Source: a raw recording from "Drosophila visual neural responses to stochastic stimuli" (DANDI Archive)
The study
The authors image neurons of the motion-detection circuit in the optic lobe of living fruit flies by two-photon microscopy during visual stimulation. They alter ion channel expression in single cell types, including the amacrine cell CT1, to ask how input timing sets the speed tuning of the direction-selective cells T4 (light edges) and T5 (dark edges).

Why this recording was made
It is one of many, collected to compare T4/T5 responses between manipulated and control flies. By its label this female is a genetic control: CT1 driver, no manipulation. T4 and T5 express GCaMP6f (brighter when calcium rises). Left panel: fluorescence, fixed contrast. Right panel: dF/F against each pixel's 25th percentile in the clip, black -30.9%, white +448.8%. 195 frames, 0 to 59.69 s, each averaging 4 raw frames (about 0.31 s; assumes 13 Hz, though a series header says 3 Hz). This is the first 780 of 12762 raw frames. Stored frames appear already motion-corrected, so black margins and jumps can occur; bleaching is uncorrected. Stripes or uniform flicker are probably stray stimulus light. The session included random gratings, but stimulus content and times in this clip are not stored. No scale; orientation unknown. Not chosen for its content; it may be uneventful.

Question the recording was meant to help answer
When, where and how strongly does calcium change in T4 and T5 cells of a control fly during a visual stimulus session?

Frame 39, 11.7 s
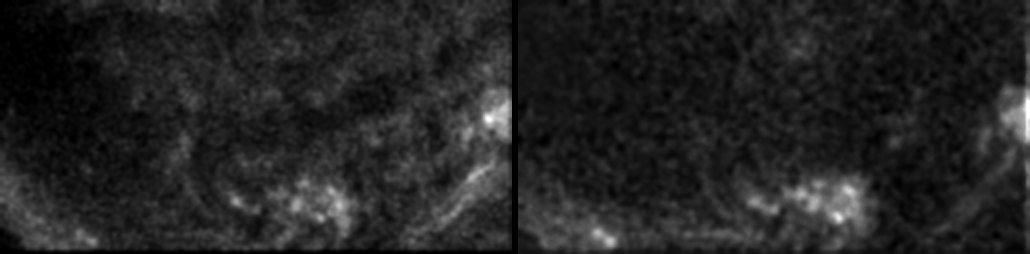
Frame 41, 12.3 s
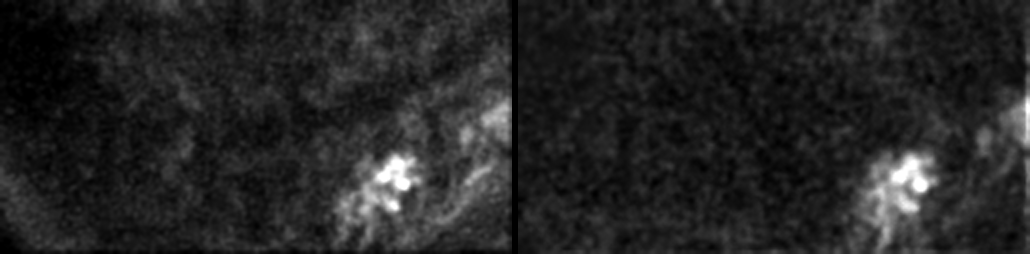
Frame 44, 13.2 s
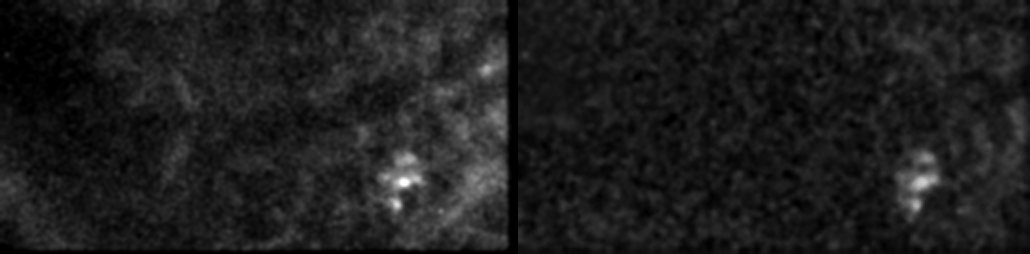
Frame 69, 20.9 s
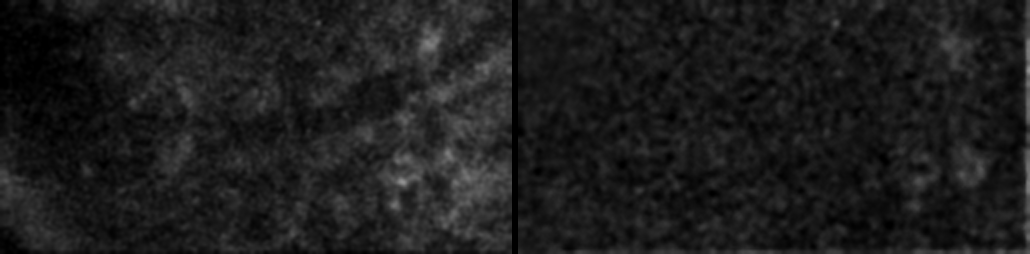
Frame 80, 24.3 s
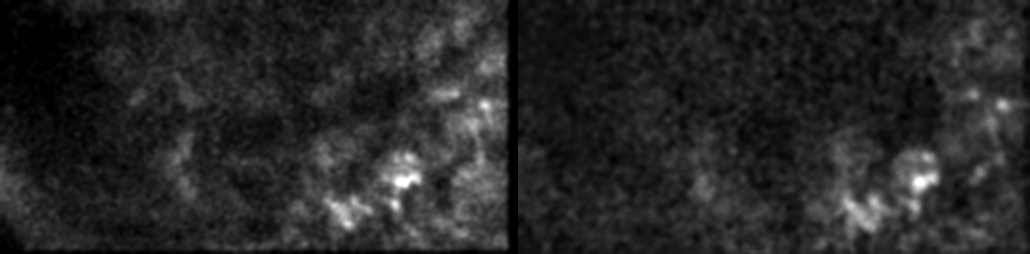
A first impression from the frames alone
Opposing waves have mirror-image timing, as one retinotopic axis swept both ways would give. Folding the movie on a quarter of the 48.6 s repeat (about 12.15 s) puts the waves in order. The edge-ward waves reach mid-field about 0.6 s before the core (23.7 then 24.3 s; the core is also reached at 12.3 s). The reverse waves pass the core at about 33.8 and 45.5-45.8 s, then mid-field at 34.5 and 46.8 s. Within the folded cycle, the two arrival times at the core and the two at mid-field add up to roughly the same value. That is expected if an edge crosses the same visual axis at similar speed in each direction. This goes beyond the notes' reversal of direction, because it predicts arrival times for every other site and could give the sweep speed without the stimulus log. The symmetry and its cause are inferred from a few sites read at 0.3 s steps.

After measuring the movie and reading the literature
Opposite activity sweeps are roughly mirror-timed
In all six flies examined, activity in motion-detecting cells sweeps across the tissue one way and later back, and in general places reached early on the way out are reached late on the way back, as expected if one visual edge crosses the same part of the eye's map in both directions, although what the flies were shown is not recorded.

Two tests come first because they could not be done: there is no stimulus log, and the unbinned frames are not available. What the flies saw, and which cells responded, is therefore inferred. An exact mirror, slope -1, also came out against in many pairs; only the reversed order is general.

T4 and T5 cells signal the direction of moving edges and are laid out as a map of visual space, so a moving edge should light up a travelling band. This fly shows four bands, two toward the right of the picture and two back, at similar speeds (172-188 px/s in the enlarged picture). At the reader's two sites, forward and reverse times add up to values that agree to 0.11-0.25 s in 4 of 4 pairs. Along the central strip, 4 of 4 pairs are anticorrelated (rho -0.80 to -0.93) and same-direction pairs positively correlated. The strip was chosen after seeing the maps. Over this fly's whole field only 2 of 4 pairs are significantly anticorrelated, one is not, and one goes the other way. Pairs with the first reverse sweep have slopes of about -2, the core has later responses, and one patch misses the sum by 0.5-1 s.

Five other flies were opened. The sweeps occur at nearly the same clock times in all six. First-forward against first-reverse latency is negative in 6 of 6; over all testable pairs, 20 of 22 are negative, 16 significantly, and same-direction pairs are positive in 10 of 11. Raw fluorescence and half-rise times agree, and windows away from the sweeps give no testable pair. Averaging four frames blurs times but cannot reverse order. Large black margins affect sweep frames in some other movies, most in rec_15982628, but not in the main movie or rec_15983210, which shows the effect in 4 of 4 pairs.

A shared schedule across six flies makes an intrinsic wave very unlikely. The best reading, at about 0.88, is a stimulus moved both ways along roughly one retinotopic axis. Tilted axes remain possible (0.08). Separate layers for the two directions are suggested in the main movie by low pixel overlap but hardly in most others.

The source paper could not be read, and its record is silent. The nearest paper opened, PMC8769539, already turns edge response times into receptive-field positions with a delay correction. What remains is a direct latency comparison, a useful consistency check that follows from the known map. A delay difference in the RNAi fly is weak: one fly, and only the forward sweep is late.

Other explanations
1) Sweeps along two tilted axes that look opposed in this plane: about 0.08. For: slopes away from -1, the patch below the strip, 2 of 22 positive pairs. Against: near-constant sums at the named sites and in several flies; not excluded without the log. 2) Moving bar or grating onset instead of an edge: fits the timing equally well; a variant of the best explanation that cannot be told apart here. 3) Intrinsic spreading wave: about 0.01; six flies keep the same schedule. 4) Motion, focus or image repair: about 0.01 for the main movie, with shifts at most 1.8 px and no black margin above the 3% test in sweep frames. Not clean elsewhere: large margins occur in sweep frames in rec_15982628 (38 frames), rec_15982917 (7), rec_15982890 (4) and rec_15983044 (1), but rec_15983210 is free of them and shows the effect in 4 of 4 pairs. 5) Analysis windows or baseline forcing the sign: about 0.01; same-direction pairs come out positive in 10 of 11, raw fluorescence and half-rise agree, and windows without sweeps give nothing.

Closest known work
Nearest, passages opened: PMC8769539, T4/T5 GCaMP6f in the lobula plate with ON and OFF edges at 20 deg/s in four or eight directions; receptive-field centres back-projected from response traces with a 9.6 deg delay correction; retinotopic maps. Same: response time to edges of several directions encodes map position, with a delay to correct. Left as new: only a direct forward-against-reverse latency comparison across tissue, which I did not see in the passages read and which follows from the known map. PMC13211874 (passages opened): T4/T5 recordings start with ON and OFF edges in four directions; no mirror-latency analysis seen. PMC5047565 (passages opened): lobula plate maps for cardinal and diagonal gratings. PMC5582866 (passages opened): columnar retinotopy and four directional subtypes. PMC6823504 (passages opened): about 13 Hz fly imaging with full-field stimuli, not this result. Use of opposed sweeps to cancel delay in cortical mapping is from general knowledge; checks gave no paper that I opened on it.

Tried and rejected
Wide windows were contaminated by later core responses (strip slopes -13.0 for F1/R1, -8.7 for F2/R1, +6.9 for F2/R2, with rho -0.19 to -0.80), so narrower windows and a non-core strip were used; both choices were made after seeing the maps. Whole-field F2/R2 latency in the main movie shows no mirror (rho -0.11; +0.26). Whole-field slopes on pixels in a check were unstable, so coarse-block rank correlations are quoted. An exact slope of -1 is rejected as a general statement. Deriving stimulus speed from the sum is rejected, because crossing time and delay cannot be separated. Excerpting and averaging: each stored frame averages 4 raw frames (0.31 s), so sub-frame times are interpolated, and steps in the scatter plots reflect this; averaging blurs but cannot reverse the order of arrivals. The 60 s excerpt holds one pass of the roughly 48.7 s cycle, so the sweeps are not repeated within the main movie; the repeat lag (158-159 frames) rests on the early responses. The dF/F projection is not the cause, since raw fluorescence agrees (18 of 20 negative).

